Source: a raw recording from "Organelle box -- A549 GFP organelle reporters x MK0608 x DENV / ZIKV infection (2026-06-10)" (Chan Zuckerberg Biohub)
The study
Live A549 human lung adenocarcinoma cells carry one GFP organelle marker and one mCherry virus reporter. Wells are uninfected or infected with dengue or Zika virus, with MK-0608, an inhibitor of viral genome replication, or its solvent DMSO.

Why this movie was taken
It is one of 16 fields of well D1 (dengue virus plus 30 uM MK-0608), collected for comparison with infected DMSO and uninfected wells. Top left: GFP-SEC61B, an endoplasmic reticulum marker. Top right: label-free phase, one plane. Bottom left: mCherry pAL40, a dengue infection sensor. Bottom right: merge, GFP green, mCherry magenta. From general knowledge, not the record, such sensors are anchored in the endoplasmic reticulum and move into the nucleus once the viral protease cuts them. Four frames, at 0, 6, 12 and 18 h after the first; filming began a few hours after virus was added. 0.352 µm per pixel. GFP is a maximum projection that may miss part of the cells' depth. Contrast is fixed with gamma 0.7, and bright parts can saturate. Bleaching, drift and focus are uncorrected. Cells can move, divide or detach unseen between frames.

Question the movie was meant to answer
With MK-0608 present during dengue infection, where is the sensor signal in the cells over time, and does the SEC61B pattern or cell appearance change?

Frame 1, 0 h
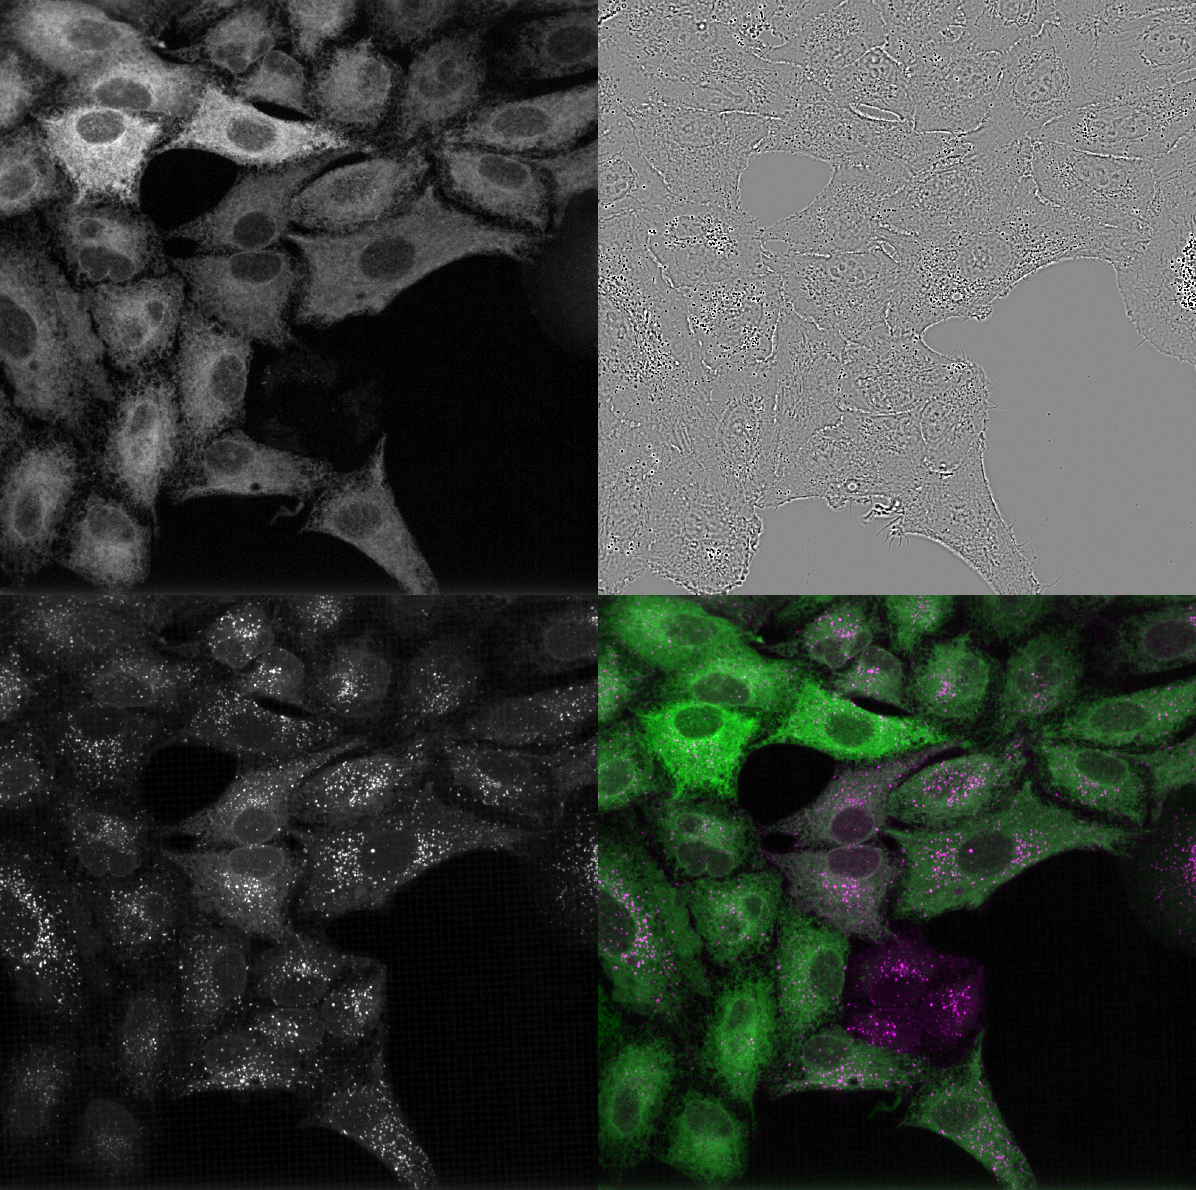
These A549 lung epithelial cells carry the organelle that dengue virus depends on: the endoplasmic reticulum (ER), where SEC61B sits in the protein-translocation channel. Incoming dengue RNA is translated there into a polyprotein, which the viral NS2B-NS3 protease helps to cut; NS5 polymerase then copies the genome on remodelled ER membrane. MK-0608, a nucleoside analogue, should block that copying but not entry or the first round of translation, so little protease should build up. The pAL40 sensor tests this: if it works like related sensors, cutting frees mCherry from the ER to enter the nucleus.

At this early stage the cells look healthy and show no sign of protease activity. SEC61B forms a fine network out to the cell margins and outlines nuclei that stay dark, without the dense perinuclear mass expected of advanced infection. The sensor is dimmer in nuclei than in cytoplasm, and two neighbouring cells show it on the nuclear rim, consistent with ER anchoring. Its bright cytoplasmic puncta are probably mCherry surviving in lysosomes, or aggregates. Reporter levels vary: one small group almost lacks SEC61B yet has puncta. Phase shows flat, spread cells bordering open gaps. Infection this early could look identical without drug.

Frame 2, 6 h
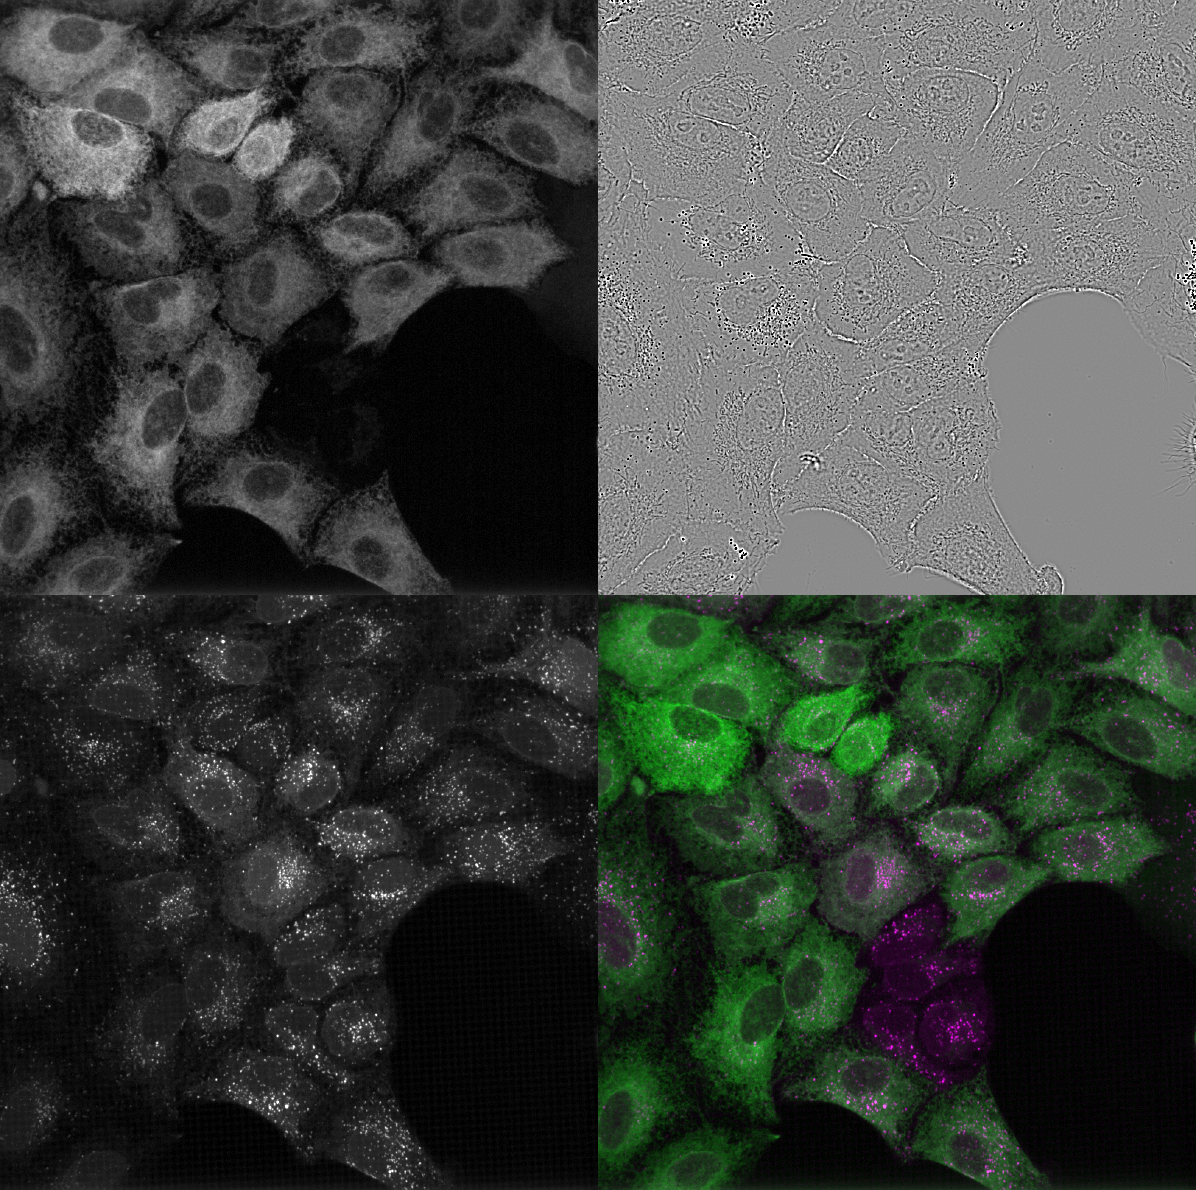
The cells keep moving and probably dividing, and in most of them viral protease has not yet built up enough to release the sensor. The small gap in the sheet has closed as neighbours spread into it. Two small, strongly SEC61B-positive cells now sit side by side near where one large bright cell lay, probably its daughters, though the division fell between frames. The SEC61B-poor group persists, now with about four nuclei, as expected if low reporter expression is inherited.

SEC61B remains a fine network reaching the cell margins, without a new dense perinuclear mass. In most cells the sensor stays mainly cytoplasmic, with puncta often gathered beside the nucleus, where lysosomes commonly cluster. A large cell at the field edge is the clearest exception: its nucleus was dark at 0 h and is now filled with diffuse mCherry while SEC61B still leaves it dark, which suggests early cleavage. A second cell at another edge may be doing the same, less distinctly. In two fields of an infected DMSO well, roughly 25 to 30 nuclei per field have already filled by this time, so too little elapsed time does not explain the quiet here; slower protease accumulation with MK-0608 probably does, although only one well of each kind was compared.

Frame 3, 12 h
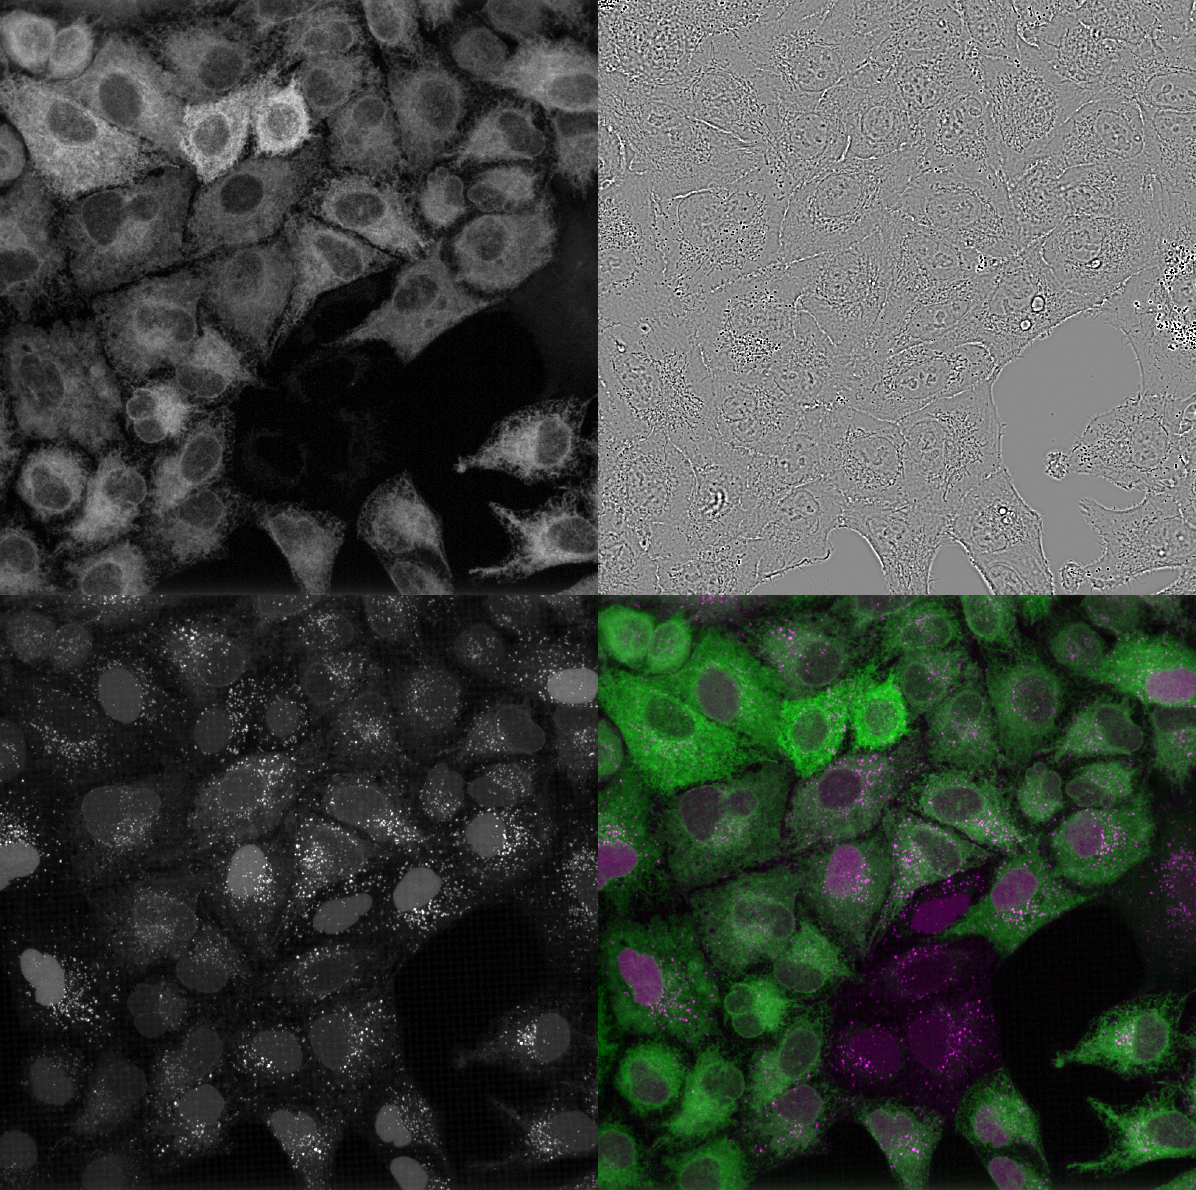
The sensor has now moved into many nuclei, so dengue protease is active despite MK-0608. At 6 h most nuclei were no brighter than the cytoplasm; now roughly a dozen are strongly filled with mCherry and about as many again faintly, sharply outlined against dimmer cytoplasm. Large nuclei near the edge where early filling appeared at 6 h are now among the brightest. One SEC61B-poor cell also has a bright nucleus, so the shift does not depend on the GFP marker. Uninfected wells, with or without the drug, show no such nuclear filling at this time, so neither the drug nor cell ageing explains it.

The ER has changed little by comparison. In several cells SEC61B is concentrated beside an indented or lobed nucleus, but similar cells occur in uninfected wells, so this cannot yet be called viral remodelling. It falls well short of the compact, bright juxtanuclear masses that many infected DMSO cells have by now.

A complete block of protease supply is therefore unlikely: replication may be escaping the drug, or protease from incoming genomes may suffice. Infected DMSO fields already have most nuclei filled at 12 h, so the response here is delayed rather than absent. The sheet remains attached, without widespread death.

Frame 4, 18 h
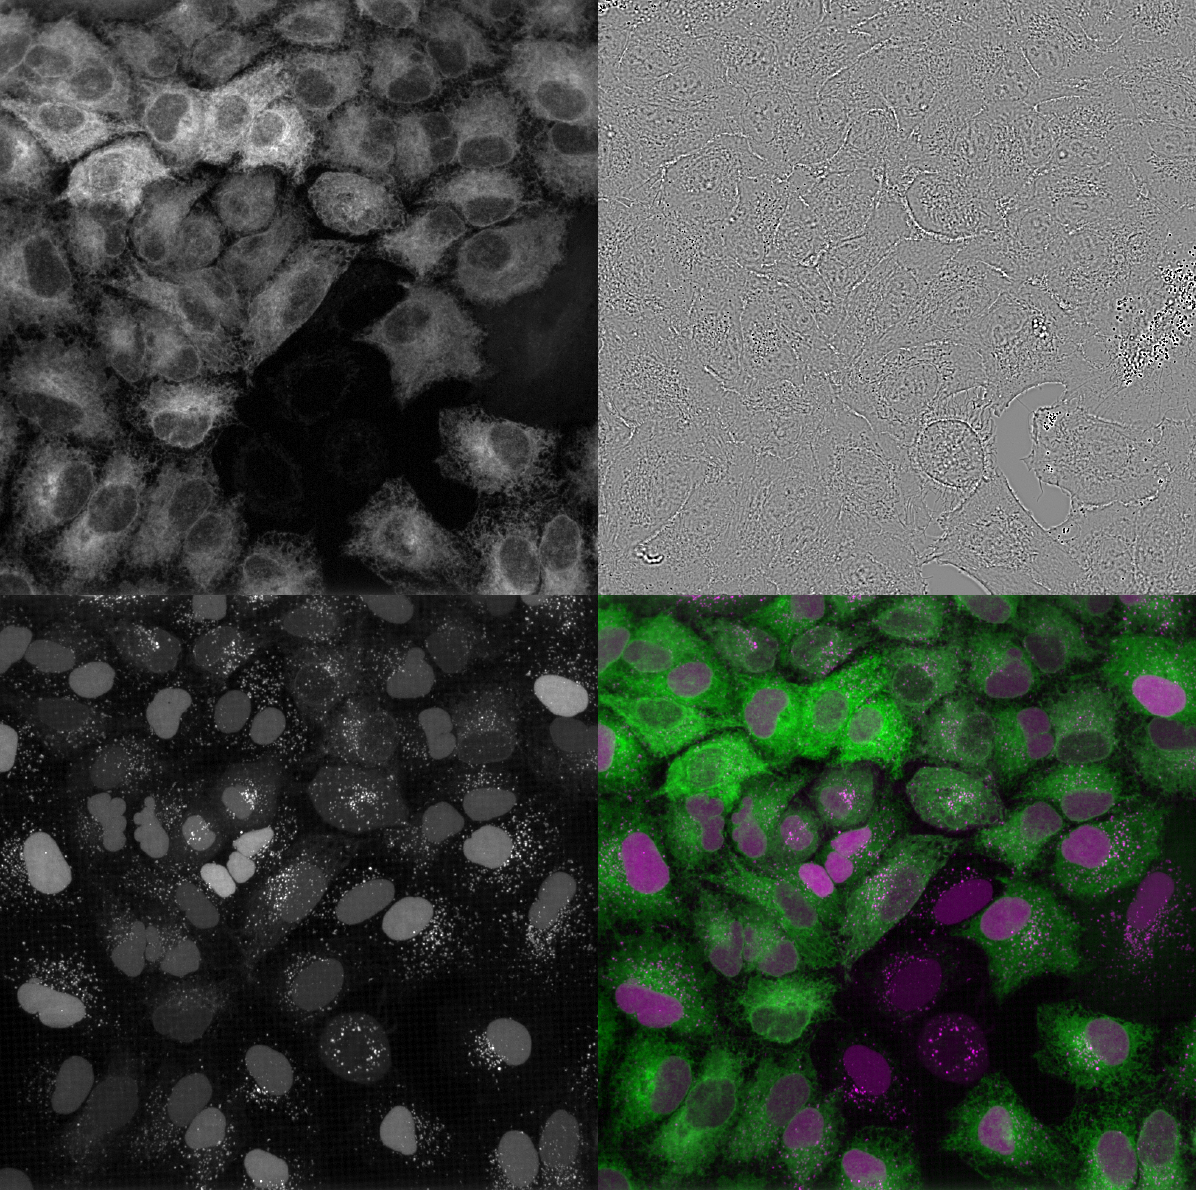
The protease signal has spread through most of the sheet: about 45 nuclei are now clearly filled with mCherry, and many of their cytoplasms hold little besides puncta. Most of the SEC61B-poor group share the shift. Ongoing cleavage and nuclear import would explain this. Uninfected wells with and without MK-0608 keep the sensor cytoplasmic at 18 h, which makes virus-independent cleavage unlikely. As many nuclei are now filled as in infected DMSO fields at 12 h, so the drug probably slowed protease accumulation by about 6 h without stopping it.

A few cells lag. Two rounded ones, one of them SEC61B-poor, show diffuse sensor and no distinct filled nucleus; they may be in or near mitosis, when nuclear mCherry would mix with cytoplasm, so they need not be uninfected.

SEC61B still reaches the margins as a network and is concentrated beside the nucleus in several cells, more often than in uninfected wells at this time but far less than in infected DMSO cells, whose ER forms compact bright masses. ER remodelling has therefore probably begun weakly. More nuclei look lobed, which uninfected crowded cells also show, and a central cluster of small, bright nuclear bodies could be fragments or crowded daughters. Spreading cells have narrowed the open gap, and widespread death is still absent.

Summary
Dengue makes its proteins and copies its RNA on the ER, which GFP-SEC61B marks here. If the sensor works like a published ER-anchored reporter, viral protease releases the fluorescent protein and a nuclear localization signal carries it into the nucleus (PMC9640912). MK-0608 should limit copying of the genome, and so protease supply.

At 0 h the sensor was cytoplasmic, with puncta and a nuclear rim clearest in two cells; nuclei were mostly darker. At 6 h this largely persisted, with one or two early nuclear signals at the field edges. By 12 h roughly a dozen nuclei were strongly filled and about as many faintly. By 18 h about 45 were filled, and many cytoplasms retained little besides puncta. Cleavage and import probably explain this, so protease accumulated despite the drug.

SEC61B remained a network, with modest concentration beside some nuclei at 12 and 18 h. The cells kept moving, probably divided, and nearly closed the open gap without widespread death.

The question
Sensor location is clear: mainly cytoplasmic at 0 and 6 h, nuclear in about half the cells at 12 h (strongly in a minority), and nuclear in most at 18 h. SEC61B changes modestly. Juxtanuclear ER beside lobed nuclei also occurs in uninfected wells; by 18 h it is commoner here than there, but it stays far short of the compact bright masses that most infected DMSO cells form from 12 h. The cells stay attached and spread.

Comparison wells suggest what MK-0608 did. Two infected DMSO fields had about 25 to 30 filled nuclei at 6 h and nearly all at 12 h, so the treated field, and a second one from its well, ran about 6 h behind. At 18 h the treated nuclei were also roughly a quarter to a third dimmer. Uninfected fields, with or without drug, showed no nuclear filling, so the shift needs virus and the drug does not cause it. The drug therefore delayed the response and probably weakened ER remodelling, without preventing protease activity. This compares one well of each kind. The movie cannot separate incomplete inhibition from protease translated off incoming genomes; reported EC50 values of 5-15 µM for this compound against flaviviruses including dengue (PMC4862633) make incomplete inhibition at 30 µM plausible.

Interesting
1. The sensor responds almost as widely with MK-0608 as without it, yet the ER is far less remodelled at 18 h. Perhaps little protease is enough to empty the ER of sensor, while dense ER masses need more viral product; the treated cells may simply be earlier in the same course. Filming beyond 18 h, with double-stranded RNA and NS3 staining, would tell these apart. Lobed nuclei are a poor readout, because they also occur at 0 h and in uninfected wells.

2. Puncta persist at 18 h after diffuse cytoplasmic sensor has faded. They are also present in uninfected wells, so infection does not make them. They may be lysosomal mCherry that protease cannot release, since mCherry keeps fluorescing in lysosomes (PMC3931630). The persistence is clear; their identity is a guess. LAMP1 or LysoTracker co-imaging would test it.

3. Switching is uneven: a few cells lag, including two rounded ones with diffuse sensor, while a compact central cluster has similarly bright nuclei (18 h). Mitosis may mix nuclear mCherry into the cytoplasm, and daughters may inherit similar viral or sensor loads. Confidence is low because divisions fell between frames. Imaging every 10-15 minutes with a DNA marker, followed by viral RNA staining, would separate division from absence of infection.

